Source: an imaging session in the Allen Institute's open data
# Fast motion quiets most neurons in a running mouse's visual cortex while a thin band of cells keeps pace

A blank grey screen did not leave this patch of primary visual cortex (V1) idle. Its neurons were nearly as active on grey as during slowly drifting stripes, and more active than during fast ones. Higher contrast mainly changed which cells were active. The fastest stripes suppressed more than half the neurons, yet at one depth, about 244 µm, nearly a quarter of the cells preferred fast motion and many followed it cycle by cycle. Cells with the same preference near the surface, and in the deepest plane, waited about a quarter of a second before responding at all.

The animal supplied a second surprise. It ran for the whole hour, about 1.1 km, and with no task to perform it sped up for two stripe orientations and not for the other two.

## The circuit and the experiment

V1 receives the retinal image through the thalamus, whose axons end most densely in layer 4 and the lower part of layer 3. Local excitatory cells amplify this input and inhibitory cells restrain it. Among the inhibitory types, somatostatin (SST) cells suppress excitatory cells when stimuli are large and strong, while VIP cells suppress SST cells and are active during running.

In this Allen Institute session, a five-month-old female mouse expressed the calcium indicator jGCaMP8s, confined largely to cell bodies, in excitatory and inhibitory neurons alike. The two classes cannot be told apart here. Eight planes, each 400 µm across and spaced about 40 µm apart from 41 to 324 µm deep, were imaged about 11 times a second. They held 2,382 neurons once likely duplicates were removed.

The mouse watched gratings of a single stripe width, 25° per cycle, drift in eight directions, each for two seconds with one second of grey between. Two blocks varied contrast from 5% to 80% at a drift rate of one cycle per second (1 Hz). Two others varied drift rate from 1 to 15 Hz at 80% contrast. There were 1,090 gratings, 30 blank trials, and six minutes of grey halfway through. The neurons' responses show that the logged stimulus times were one second late, so timings here run from the earlier onset.

Activity is given as ΔF/F, the fractional rise in fluorescence above a cell's usual level. Zero therefore does not mean silence. The mouse averaged 29 cm/s and exceeded 5 cm/s 99% of the time, so everything below describes running cortex. No pupil or eye measurements were available.

## 1. Contrast exchanges one set of active cells for another

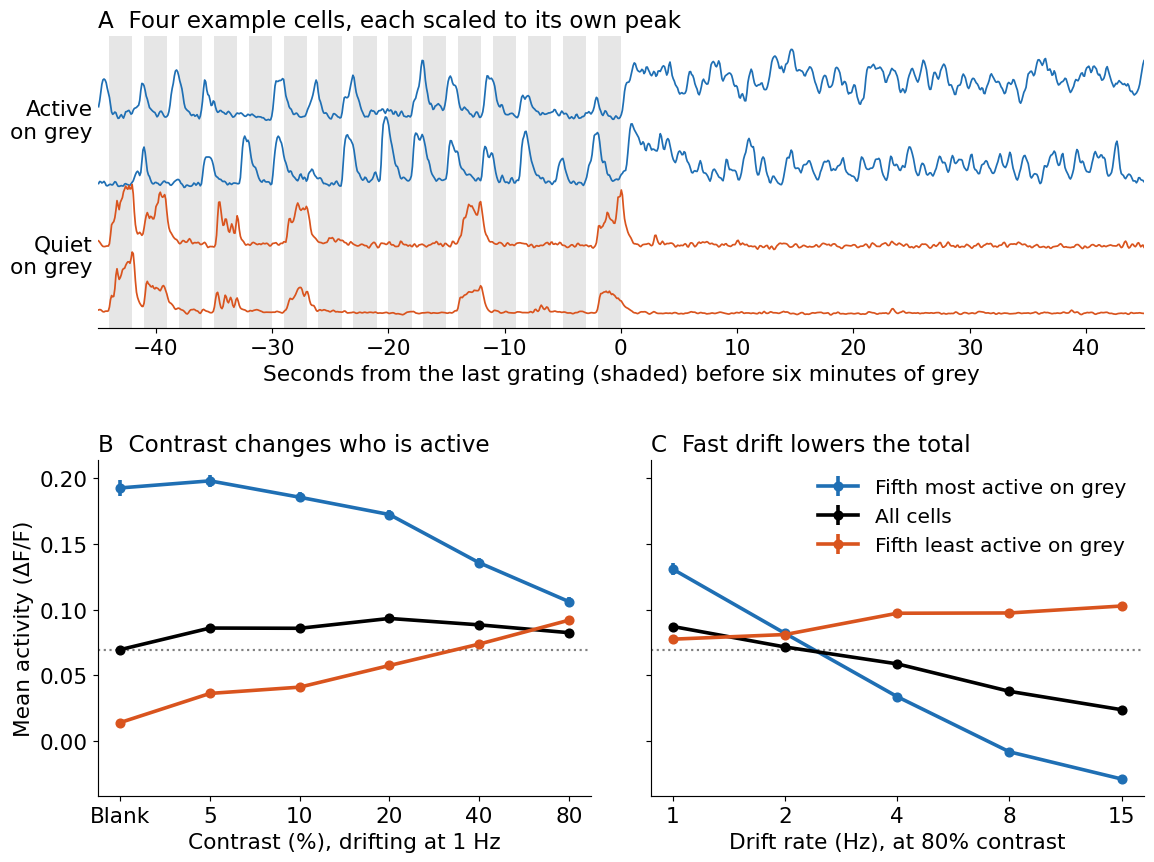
A sixteenfold rise in contrast left total activity almost unchanged. The average cell sat at 0.070 on blank trials (dotted line), 0.086 at 5% contrast, 0.093 at 20% and 0.083 at 80%. Strong gratings did evoke a larger initial burst, but that advantage was gone within a second.

Beneath the flat average, two populations moved in opposite directions until they almost met. The fifth of cells most active during the long grey period supplied 61% of the signal there. Measured on separate trials, they fell from 0.19 on blanks to 0.11 at 80% contrast. The least active fifth rose from 0.014 to 0.092. Overall, 80% contrast significantly raised activity in 40% of cells and lowered it in 24%, averaging over directions. The pattern of activity across cells on grey resembled the pattern at 5% contrast (correlation 0.74), was less like that at 20% (0.48), and had little in common with that at 80% (0.10). Adjusting for running speed left the average just as flat.

The probable mechanism is inhibition that grows with the input, so that newly driven cells displace those already active. Millman and colleagues (2020, eLife) found that SST cells in V1 respond at high contrast, while VIP cells prefer low contrast and are suppressed by high. Some of the grey-active cells here may be VIP cells. But a quarter of all neurons is far more than that rare class could supply, so many suppressed cells are probably excitatory.

## 2. Fast drift suppresses the population but strongly drives a band of cells near 244 µm

The balance broke when the stripes moved faster. Mean activity fell from 0.087 at 1 Hz to 0.059 at 4 Hz and 0.024 at 15 Hz. Firing estimated from the calcium signal dropped to 55% of its level on grey. At 15 Hz, 62% of cells were significantly below their blank level, or 58% with the glow of surrounding tissue left in. The remaining activity was concentrated: for a given direction, the most active 5% of cells carried 69% of the above-baseline signal, against 36% at 1 Hz and 28% on grey.

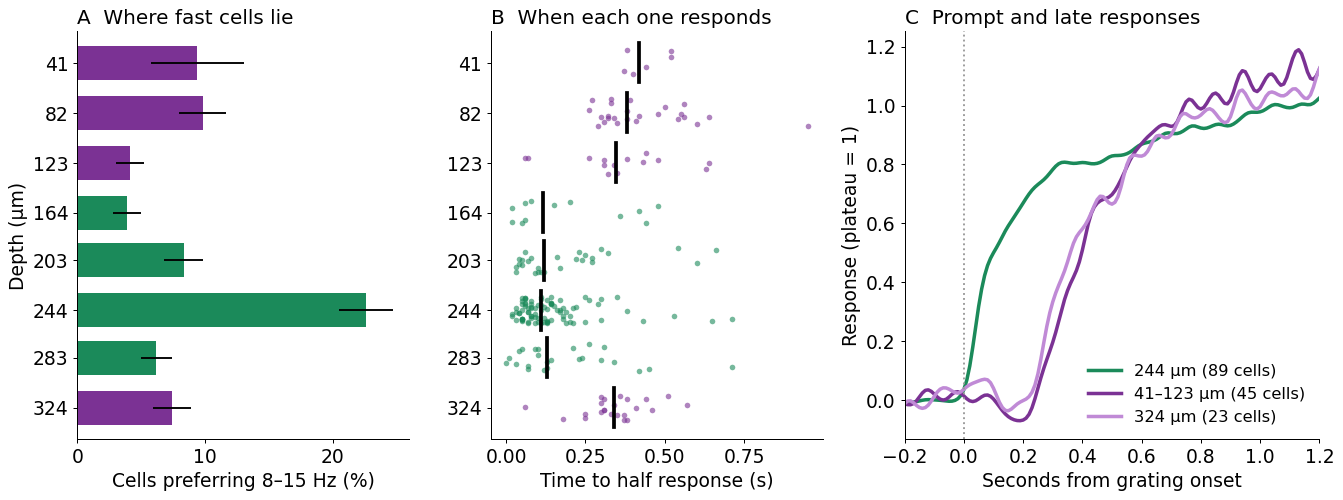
Against this background, 220 cells responded clearly and best at 8 or 15 Hz in both halves of the session. These fast cells made up 23% of the neurons at 244 µm (89 of 393) and only 4–10% at every other depth, although a looser definition adds a smaller peak of about 16% at 82 µm. Their responses at 244 µm were large, with a median of 0.79 above grey, enough to hold that plane's average at about its grey level at 15 Hz.

Their neighbours were not spared. At 244 µm, 55% of cells were suppressed, and the cells outside the fast group fell on average from 0.09 on grey to 0.01. Just 39 µm deeper, 85% were suppressed. Suppression was mildest at 82 µm, the first plane densely packed with cell bodies, where it reached only 31% of cells and estimated firing stayed at 86% of its grey level.

Many fast cells in the band tracked individual stripes. Of the 89, 65 rose and fell in step with an 8 Hz grating and 44 with a 15 Hz grating, where chance would give about one. In the slow calcium signal, these ripples were about a fifth and a tenth of the sustained response. They are detectable because the images caught different moments of the cycle on different trials. Different cells peaked at different moments, which argues against stray light from the screen.

The band was clear among both dim and bright cells, and the diffuse signal around them fell at high drift rates, so background glow does not explain it. Within a plane, fast cells were only slightly clustered.

Cells that respond promptly and follow each cycle are probably close to thalamic input. Mouse visual thalamus prefers higher drift rates than V1 does (Camillo and colleagues, 2020, Frontiers in Neuroscience), and running strengthens its responses to those rates (Aydın and colleagues, 2018, Nature Communications). A plausible reading is that fast input excites a thin sheet of recipient cells together with inhibitory cells that suppress the rest. The band's layer is uncertain. Its nominal depth suggests lower layer 3, but its behaviour would also suit upper layer 4, and only one plane sampled it.

## 3. Near the surface and in the deepest plane, fast cells respond a quarter of a second late

Fast cells at 244 µm reached half their sustained response in a median of 0.11 s, and most of those from 164 to 283 µm were similarly prompt. The 45 fast cells in the top three planes took 0.38 s. The 23 in the deepest plane took 0.34 s. On average these late cells showed almost no rise for the first 0.2 s and then climbed steeply (panel C above).

Those depths were not simply sluggish. Cells driven by slow gratings reached half response in 0.14–0.21 s in every plane. The delay also held between cells with similar response sizes, and in both halves of the session.

The superficial late cells had largely lost the rhythm of the stimulus: only 5 of 45 followed the 8 Hz cycle, although 9 of the 23 deep ones did. Late cells still distinguished orientation, and 18 of the 23 deep ones preferred horizontal stripes moving up or down. They rose with the same time course whether the mouse sped up or slowed down, which argues against running as the cause.

Conduction across 160 µm of cortex cannot take a quarter of a second. The late cells might be held down by an initial wave of inhibition, or they might wait for feedback from higher visual areas. Both are guesses. The measurement itself shows that cells with the same preference for fast drift, in one column of cortex, can carry it on very different timescales.

## 4. The end of a strong, slow grating briefly quiets the network

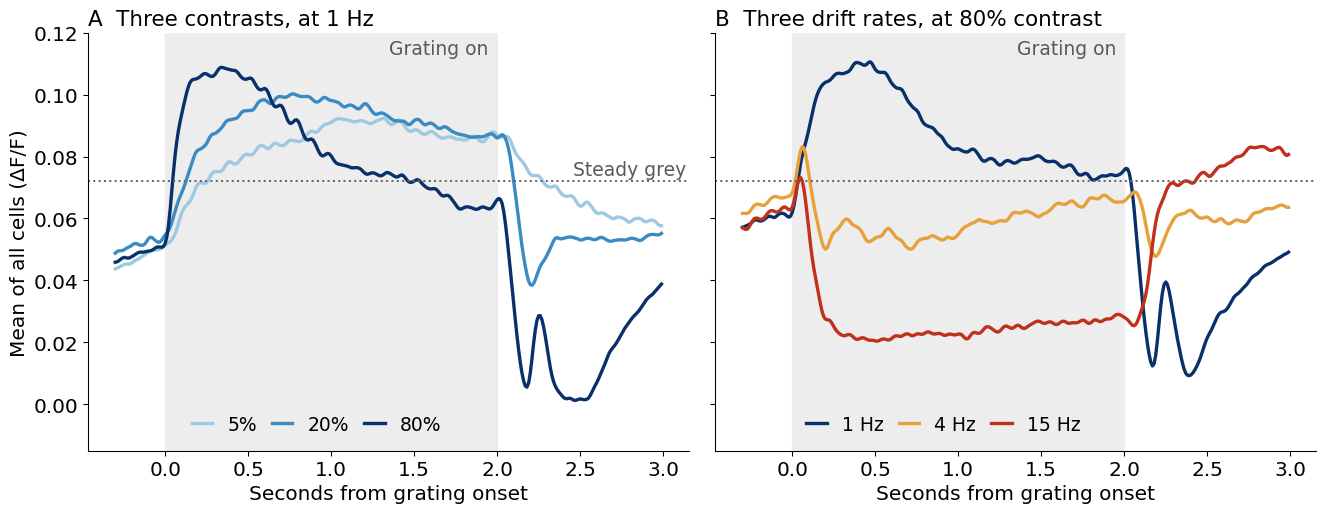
When a strong 1 Hz grating disappeared, the population did not glide back to its grey level. It dropped from 0.070 to about 0.01 within 0.17 s, rebounded briefly at 0.25 s, and fell to a second trough at about 0.4 s. It had recovered only about halfway when the next grating arrived. The drop occurred on 217 of 218 such trials and at every depth, and it took 51% of cells significantly below their blank level. Its size grew with contrast and was the same in all four blocks.

The pause was more than driven cells falling quiet, because cells that the grating suppressed fell too. One group of 66 such cells, picked out in the first half of the session, was held in the second half from 0.22 down to 0.12 by a 20% grating. Removing the grating might have released them at once. They first fell further, to 0.06, and 95% of them took part.

The pause depended on drift rate. It was small after 4 Hz gratings, and after 15 Hz gratings activity returned to its grey level within 0.3 s. It was about two and a half times larger in cell bodies than in the surrounding tissue. It was somewhat deeper when the mouse slowed, but remained three quarters as large when the mouse accelerated.

One possible cause is that the disappearance of the stripes is itself a strong visual event, which recruits inhibition just as excitation is withdrawn. Excitation that simply fades faster than inhibition would also produce a dip, and fatigue in thalamic or cortical synapses could prolong it. The rebound comes 0.25 s after a grating ends, about as long as the late cells wait after one begins, which hints that both follow an inhibitory episode of similar length. Whatever the cause, the one-second gap after a strong, slow grating was not a resting state.

## 5. Stripe orientation changes how fast the mouse runs

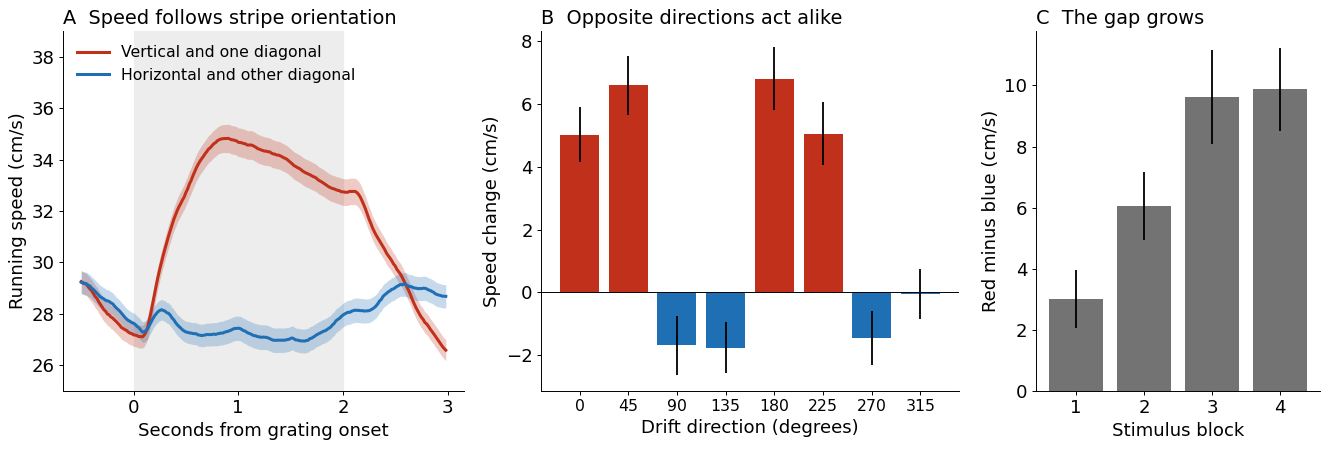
Vertical stripes and one of the diagonals raised running speed by 5.8 cm/s, about a fifth. Horizontal stripes and the other diagonal changed it by −1.3 cm/s, close to the −3.2 cm/s seen on blank trials. The two sets of trials began at the same speed and had separated by about 0.2 s. None of 2,000 shuffles of the direction labels gave an effect approaching this one. It was a bias rather than a rule, accounting for 10% of the trial-to-trial variation in speed change.

Opposite directions of drift had the same effect. That argues against a simple reflex to optic flow, which should distinguish forward from backward motion. The effect was present at every drift rate, including 15 Hz, when most of the imaged cells were suppressed. It was weak and inconsistent at 5–10% contrast.

The gap between the two orientation groups grew over the four blocks, from 3.0 to 6.0, 9.6 and 9.9 cm/s, although running also became more variable. For the strong 1 Hz gratings common to every block, it grew from 7 to 15 cm/s. The imaged cells showed no matching change. They separated the two groups almost perfectly within 0.2 s, and the sustained separation was about as large early in the session as late. Trial-to-trial fluctuations in the early cortical signal did not predict the change in speed (correlation −0.01).

Whatever grew during the hour may therefore lie outside this patch of cortex, in how visual signals were turned into movement. The bias could be innate, a product of the viewing geometry, or a relic of earlier experience. No rewards are recorded for this session, and the animal's training history was not available.

Running did not create the cells' tuning. Speed explained a median of 0.6% of a cell's variation between repeats of a stimulus, and removing its influence left tuning essentially identical.

## 6. Faint gratings have their own cells, and preferences last the hour

Of roughly 1,300 cells driven by 1 Hz gratings, a quarter preferred 5% or 10% contrast. In the half of the session not used to identify them, they responded at 0.34 above grey to 5% contrast and only about 0.07 to 80%. They were about three times as active on grey as cells that preferred the highest contrast, which links them to the population that strong stimuli displace.

Assuming the institute's usual screen arrangement, these cells leaned towards front-to-back motion, the direction that running normally produces. About 48% preferred that direction or an adjacent one, while 27% preferred the three opposite directions; an even spread would give 37.5% each. Among high-contrast cells the split was 38% to 28%. This agrees with Millman and colleagues, who proposed that VIP cells amplify weak front-to-back signals by lifting SST inhibition.

The population identified the direction of a single 5% grating on 89% of trials, against a chance level of 12.5%, using patterns learned from the other half of the session. It reached at least 99% for every other contrast and drift rate. The suppression at 15 Hz thus left enough selective cells to specify direction without error.

Preferences were mostly stable. The median cell's responses to the whole stimulus set correlated at 0.81 between session halves, about 34 minutes apart. Among 992 cells well driven by strong slow gratings, 77% kept exactly the same best direction. Alternating trials, which share any slow change, gave 0.89 and 85%. Most apparent change was therefore trial noise, with a small real shift that could reflect adaptation, arousal or the 2–5 µm by which the imaging planes drifted.

## 7. Activity on grey carries a weak trace of visual tuning

The grey-active cells resumed within a second of the last grating and stayed active for all six minutes. Cells kept their relative levels between the first and second three minutes (correlation 0.94). The pattern was not wholly fixed, however. It matched the brief grey period before the first grating only moderately (0.43), which could reflect recent stimulation, arousal or early settling of the imaging planes.

From moment to moment the cells were only weakly coupled, with a mean pairwise correlation of 0.013 once running speed and slow drift were accounted for. A small part of what they shared reflected their tuning. Cells that preferred the same direction of a faint grating correlated at 0.030, against 0.013 for cells with perpendicular preferences. The corresponding values were 0.021 and 0.014 for strong slow gratings, and 0.020 and 0.016 for fast ones. All three differences exceeded shuffled preferences, and all came from cells more than 40 µm apart sideways, too far for their light to mix. Even so, similarity of tuning explained only about 2% of the repeatable differences in correlation between pairs.

Similarly tuned neurons in mouse V1 are known to connect preferentially, which could produce this structure without a stimulus. The closer resemblance to faint gratings suggests that weak input nudges patterns that the circuit already generates, whereas strong input overrides them. Two cautions apply. Cells that prefer faint gratings are more active on grey, which makes their correlations easier to detect. A running mouse may also move its eyes across the edges of the lit screen, so some of this activity could be visual.

## What this session suggests

In this running animal, V1 maintained substantial activity with no pattern in view, and stimuli worked as much by suppressing cells as by recruiting them. Contrast redistributed the activity, fast motion concentrated it into a few cells, and the end of a strong, slow grating briefly removed most of it. The inhibitory explanations remain inferences, since no cell was identified by type. The narrow band of fast cells, the late cells near the surface and in the deepest plane, and the orientation-dependent running come from one site in one mouse, and they are the results that most need repeating.

